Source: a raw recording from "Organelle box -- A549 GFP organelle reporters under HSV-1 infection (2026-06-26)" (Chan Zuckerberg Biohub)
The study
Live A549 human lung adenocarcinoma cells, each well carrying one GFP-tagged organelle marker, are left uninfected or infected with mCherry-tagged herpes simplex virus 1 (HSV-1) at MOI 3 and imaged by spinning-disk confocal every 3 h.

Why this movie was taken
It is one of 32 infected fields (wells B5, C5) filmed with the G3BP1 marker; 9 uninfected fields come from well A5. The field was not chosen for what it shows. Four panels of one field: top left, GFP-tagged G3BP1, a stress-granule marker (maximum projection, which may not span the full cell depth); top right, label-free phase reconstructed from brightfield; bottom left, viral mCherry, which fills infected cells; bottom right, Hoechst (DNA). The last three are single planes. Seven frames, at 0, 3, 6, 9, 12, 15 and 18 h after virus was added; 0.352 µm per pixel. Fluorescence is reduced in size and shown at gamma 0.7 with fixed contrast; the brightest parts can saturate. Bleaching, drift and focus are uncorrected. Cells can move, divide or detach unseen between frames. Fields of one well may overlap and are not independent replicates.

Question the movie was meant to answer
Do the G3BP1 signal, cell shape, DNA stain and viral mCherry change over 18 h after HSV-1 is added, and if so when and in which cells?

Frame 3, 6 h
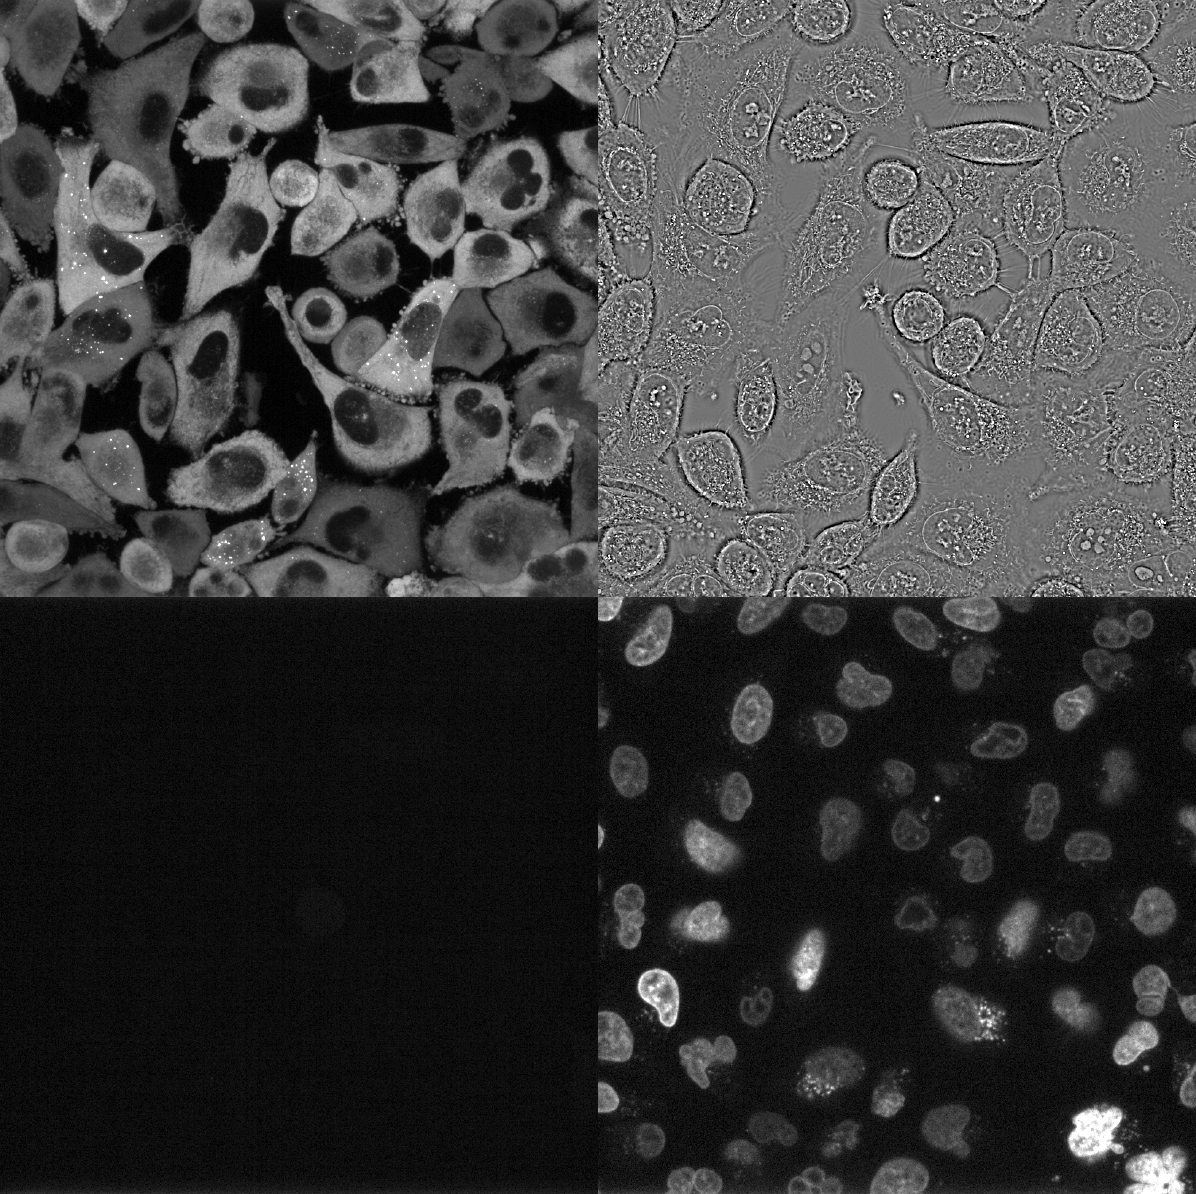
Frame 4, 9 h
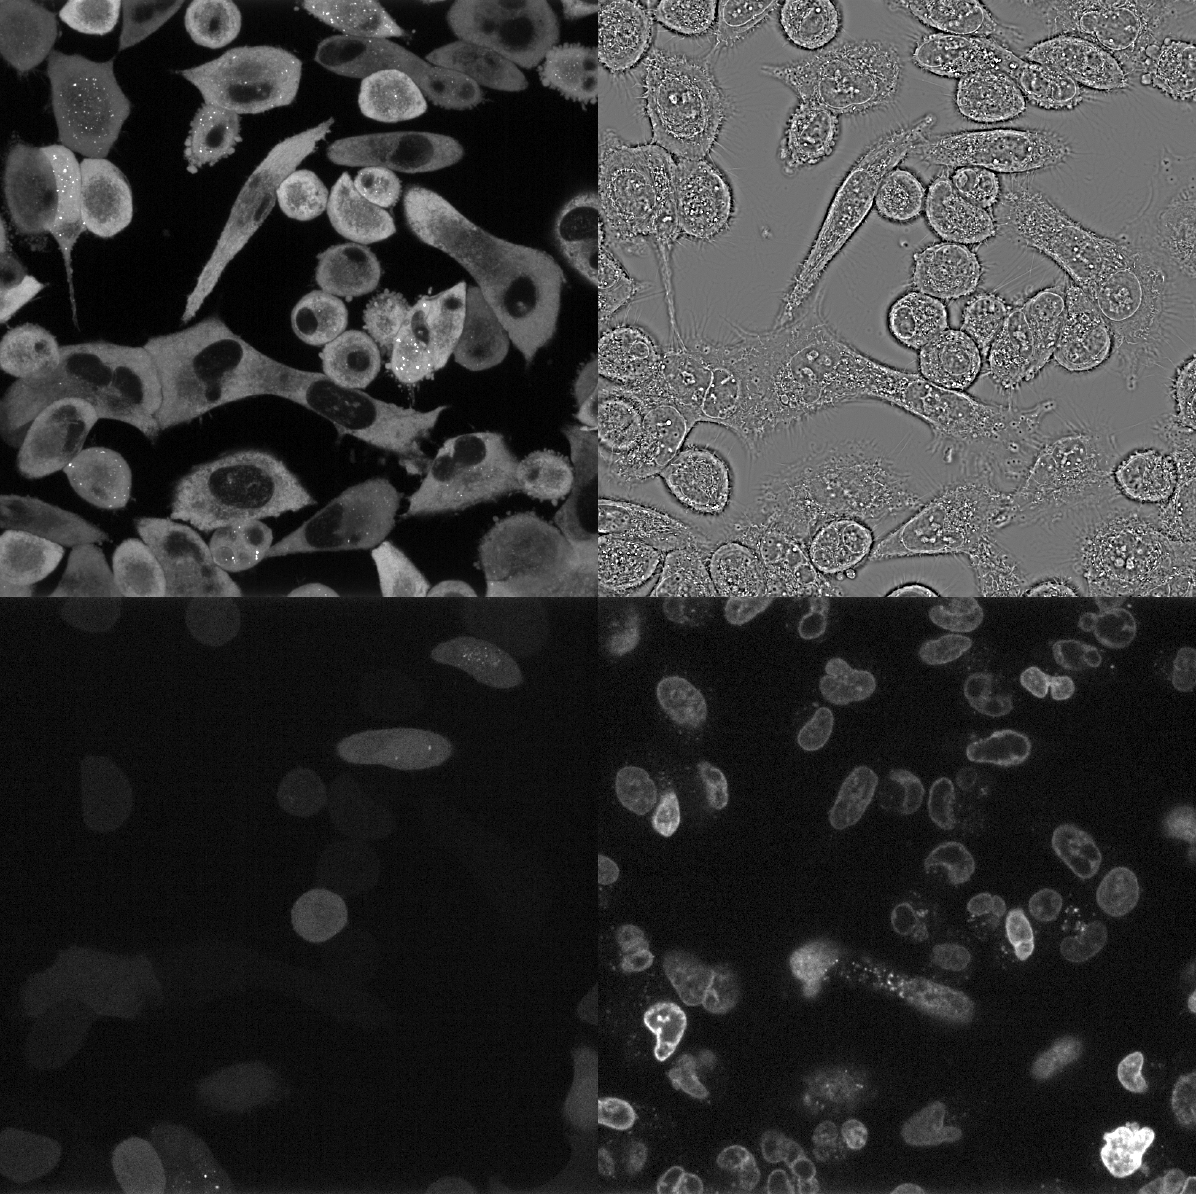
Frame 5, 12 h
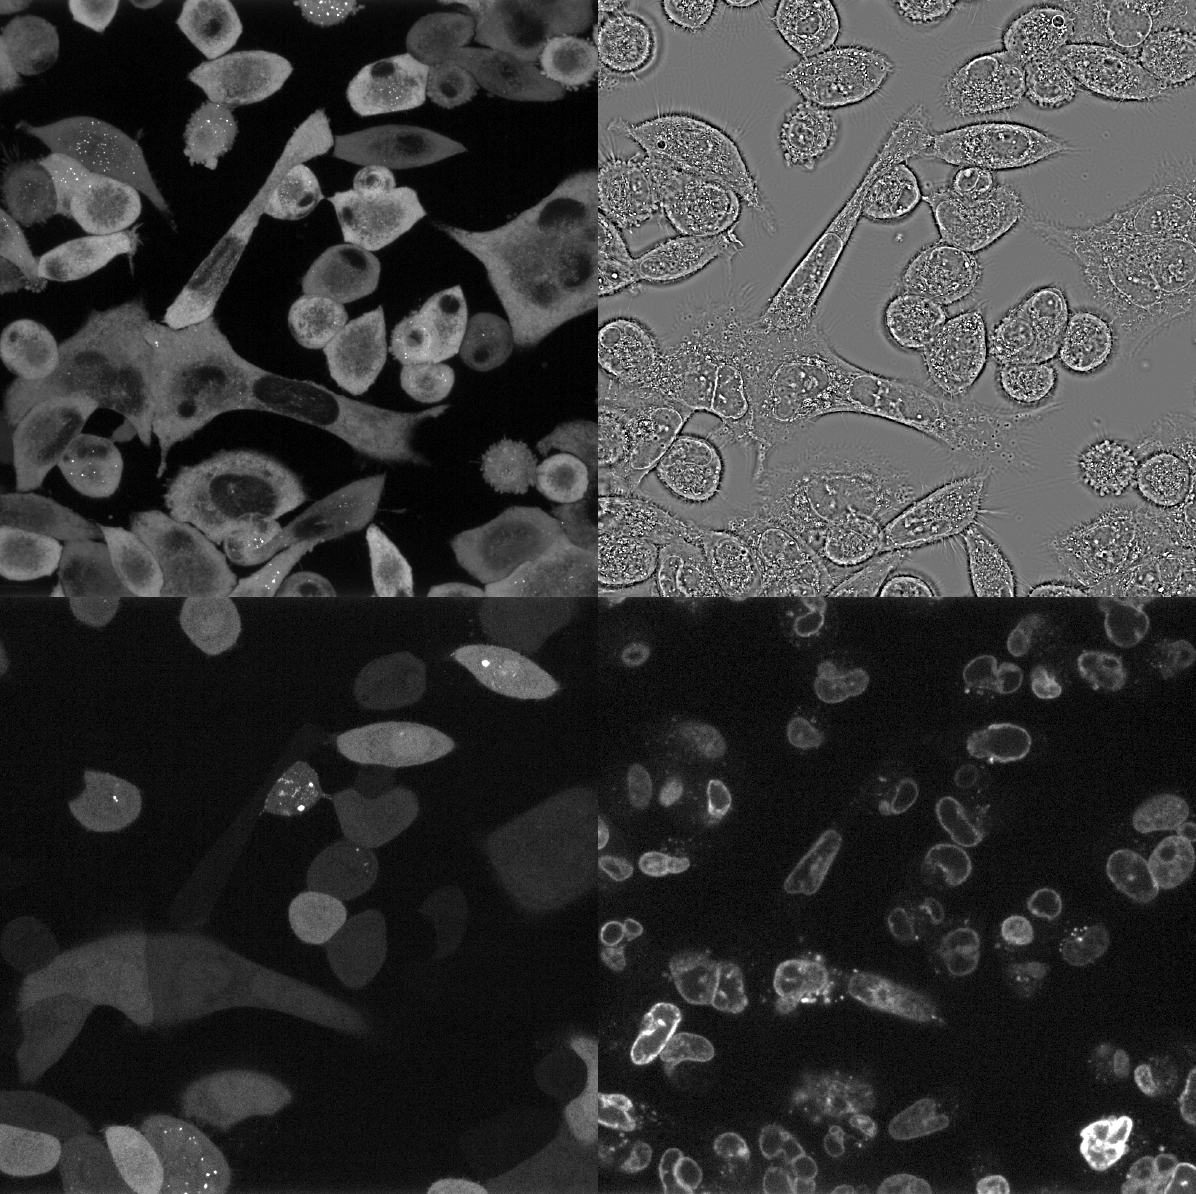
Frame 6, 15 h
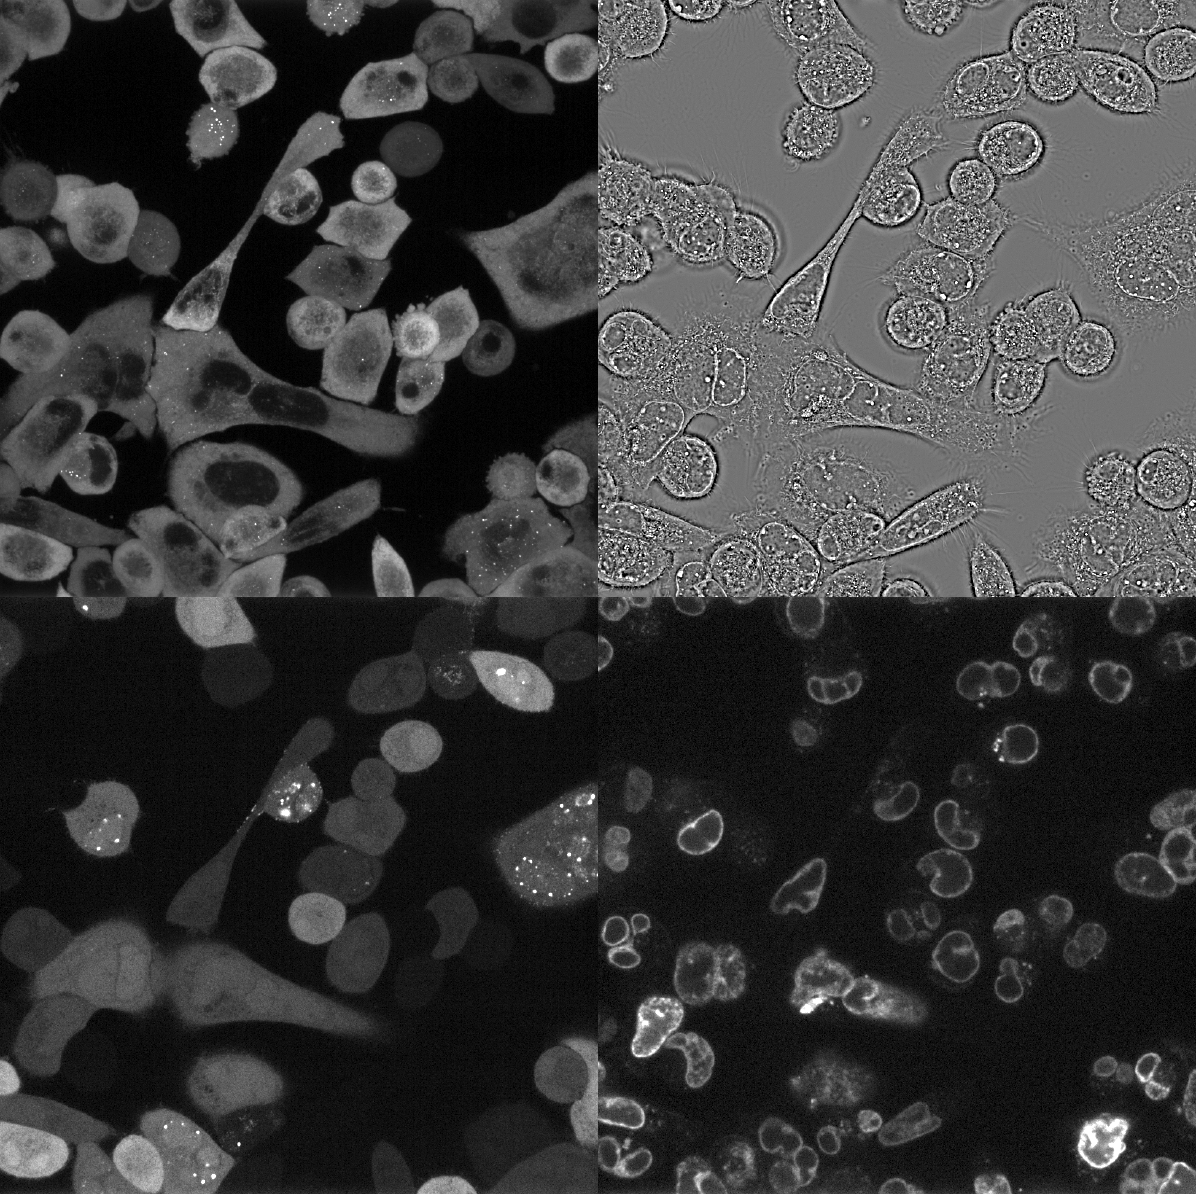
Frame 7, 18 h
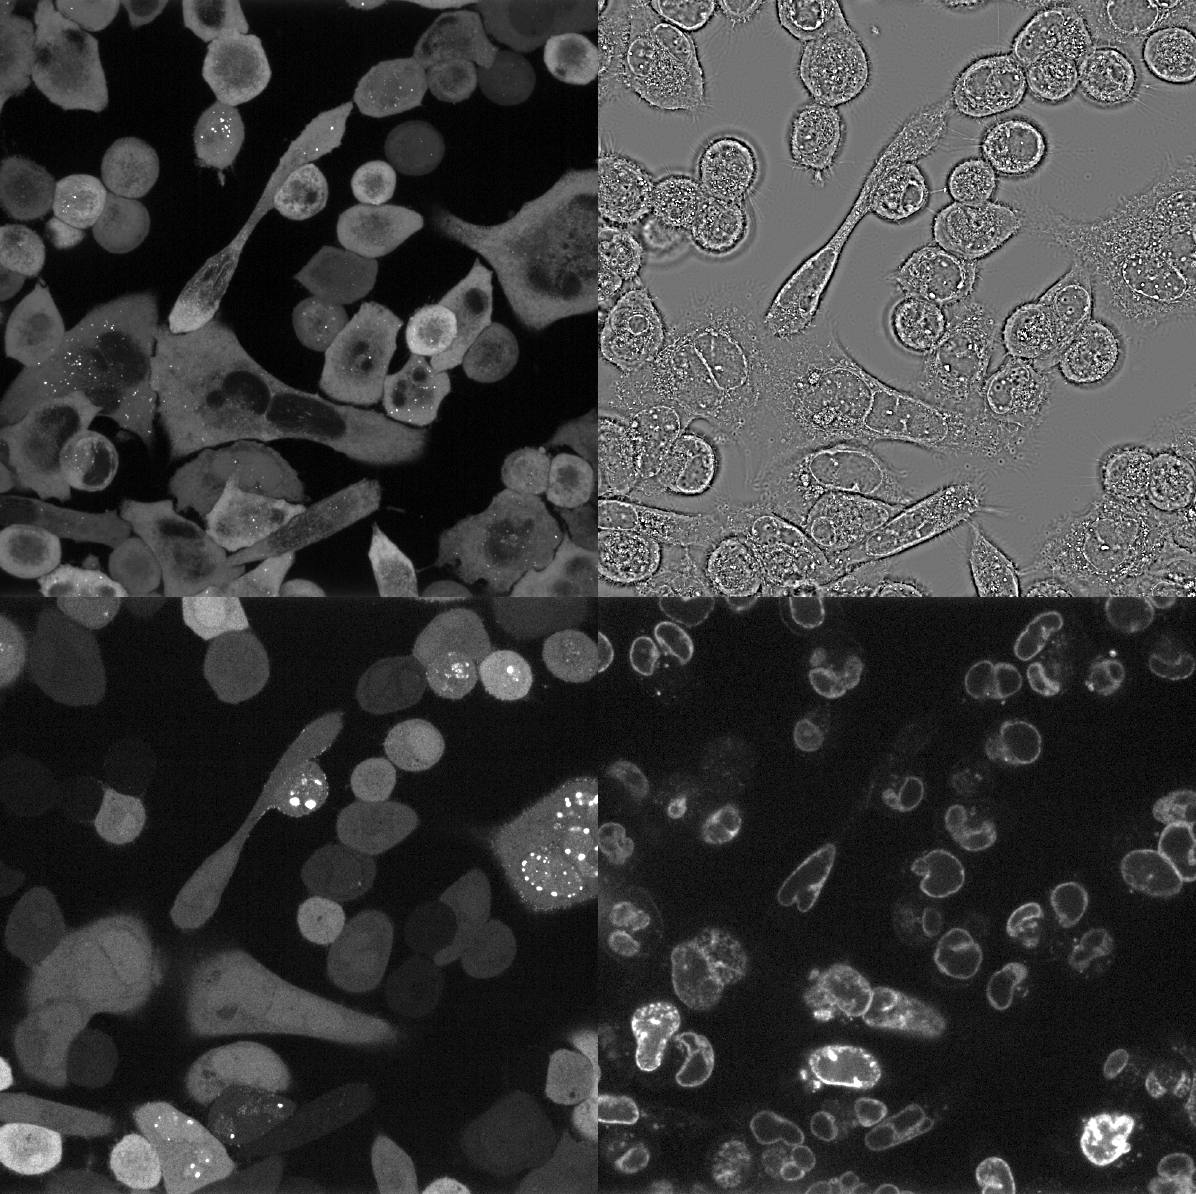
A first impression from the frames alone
Neighbouring cells with similar viral mCherry split into a granular and a diffuse G3BP1 state late in infection. Seen: both flat cells are mCherry-positive from 9 h and similar in level by 15 h. By 18 h the left cell holds dozens of G3BP1 foci and the right cell stays mostly diffuse across a visible border. Known: HSV-1 ICP34.5, Us11 and vhs oppose PKR signalling, and dsRNA in wild-type A549 can make small RNase L-dependent G3BP1 bodies (PMC7008361). Inference: the switch may be thresholded within each cell, with viral antagonism waning or RNase L activating in only one. The left cell led in expression at 9 h, so time since infection could also explain the split.

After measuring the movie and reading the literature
Infected neighbours differ in late stress-granule-protein dots
In one pair of touching virus-infected cells, one cell is full of bright stress-granule-protein dots at 18 hours and the other has few, but the second is hours behind in viral signal, and neither a switch nor a simple delay could be proved.

What could not be tested comes first: no readout of PKR, PERK or RNase L exists, and the movie ends before the right cell catches up. Neither a switch nor a delay is proved.

The contrast itself is real, in one pair. At 18 h the left of two touching flat infected cells has 34 strong G3BP1 foci, the right, almost twice its area, six (dark-peak control one and two). Foci do not follow viral mCherry, and both cells lie in one projected image. A projection missing some depth could hide foci on the right but is unlikely to make the whole difference.

The pair is not matched in infection. The right cell's median mCherry is 0.44 of the left's at 9 h and 0.75 at 18 h; at 18 h it stands where the left stood at about 13-14.5 h, before the left's late burst. That weakens the reader's claim. But a pure delay also fits badly: the right cell already had eight foci at 15 h, equivalent to left-cell 12-13 h, when the left had one at 12 h, and it did not rise by 18 h.

Both 'cells' hold two pressed-together nuclei from 9 h; the right one's probable parents were separate at 6 h, so fusion is likely. The left one's probable parent had 19 foci at 6 h, before visible mCherry, and few at 9 h; one uncertain lineage.

By eye, granular and diffuse cells are mixed in three of three other infected fields. Focus density per area at 18 h is higher in four infected fields (5.4-8.1 per 1000 um2) than in two uninfected ones (2.5), but infected cells shrink, and foci per nucleus overlap. So a per-cell rise with infection is not shown. One flat binucleate cell in well C5 exceeds the left cell's mCherry with only one and five foci (imperfect outline): reporter level alone does not set the state.

No paper accompanies the record. The nearest opened, PMC13431489, reports HSV-1-induced foci in a fraction of GFP-G3BP1 HT1080 cells, with PERK and STING involved. PMC4810271 says granules are absent with strains F and KOS but form late with vhs-defective ones; the strain here is unstated. What is left is per-cell timing in one pair. I favour asynchronous infection with transient foci at about 50%, a cell-intrinsic switch at 25% and prior history at 15%.

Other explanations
(a) Cell-intrinsic threshold switch (PKR, PERK or RNase L firing in one cell, or viral antagonism waning): about 25%. For: points (i) and (iii). Against: nothing here measures these pathways, the pair is not time-matched, and the right cell did form some foci. (b) Prior history or different viral load: the probable left lineage granulated at 6 h; about 15%. One uncertain lineage. (c) Projection, focus, bleed-through or display: about 5% for the 18 h split, since both cells lie in one projection and mCherry correlation is near zero. The maximum projection may not span the cells' depth, so it could hide foci in the right cell or account for its small 8-to-6 change. (d) Remaining about 5%: something not listed. Stress granules and RNase L-dependent bodies cannot be separated with G3BP1 alone.

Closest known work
Nearest, PMC13431489 (opened): HT1080 cells stably expressing GFP-G3BP1 infected with HSV-1 at MOI 1; the percentage of cells with foci rises at 24 and 36 h, UV-inactivated virus gives none, and a PERK inhibitor or STING knockout lowers it. Same: live GFP-G3BP1, HSV-1, only some cells granular. Different: cell line, later times, no per-cell viral reporter in the passages read. Left as new here: only the per-cell timing in one pair. PMC4810271 (opened): review stating that granules are not seen with HSV-1 F and KOS but form late with vhs-defective strains; the strain here is unstated. PMC6821131 (opened): vhs-null virus triggers PKR and stress granules in restrictive cells. PMC7008361 (opened): RNase L-dependent G3BP1 bodies in A549 after dsRNA; no HSV-1 in the passages read. PMC11234502 (opened): review; the passages returned did not treat HSV. Abstracts only: PMC8177694 (heterogeneous RNase L block of mRNA export), PMC10374626 (HSV-1 single-cell heterogeneity), PMC13426940 (adenovirus mutants).

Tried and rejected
Low-threshold counts in the pair were swamped by nuclear and edge texture. A first field-wide detector gave as many spots in uninfected as infected cells and was discarded. A stricter one gave 5.4-8.1 foci per 1000 um2 in 4 infected fields at 18 h against 2.5 in 2 controls (at 3 h 1.6-2.9 against 1.9-2.8). This does not prove more foci per cell: infected cells shrink and round, and dividing the same counts by detected nuclei gives about 1.8-2.9 per nucleus infected against 1.9-3.0 uninfected. Dark peaks at 18 h were 6-15 infected and 29-30 uninfected; subtracting them leaves about 1.6-2.8 against 1.3-2.0, still overlapping. Nuclei are over-split in infected cells, which lowers their figure. The fraction of cells with at least 5 foci also fails to separate them (0.09-0.24 infected, 0.16 and 0.31 uninfected). By eye, uninfected cells mostly show one or a few perinuclear spots rather than scattered foci. Focus count against mCherry per cell at 18 h is weakly negative in infected fields (-0.14, -0.33, -0.22, -0.36) but positive in uninfected ones (0.37, 0.80), where mCherry is background, so it is confounded and not used. The C5_4 outline includes background at 15 h and omits part of the cell at 18 h, so its foci may be undercounted.

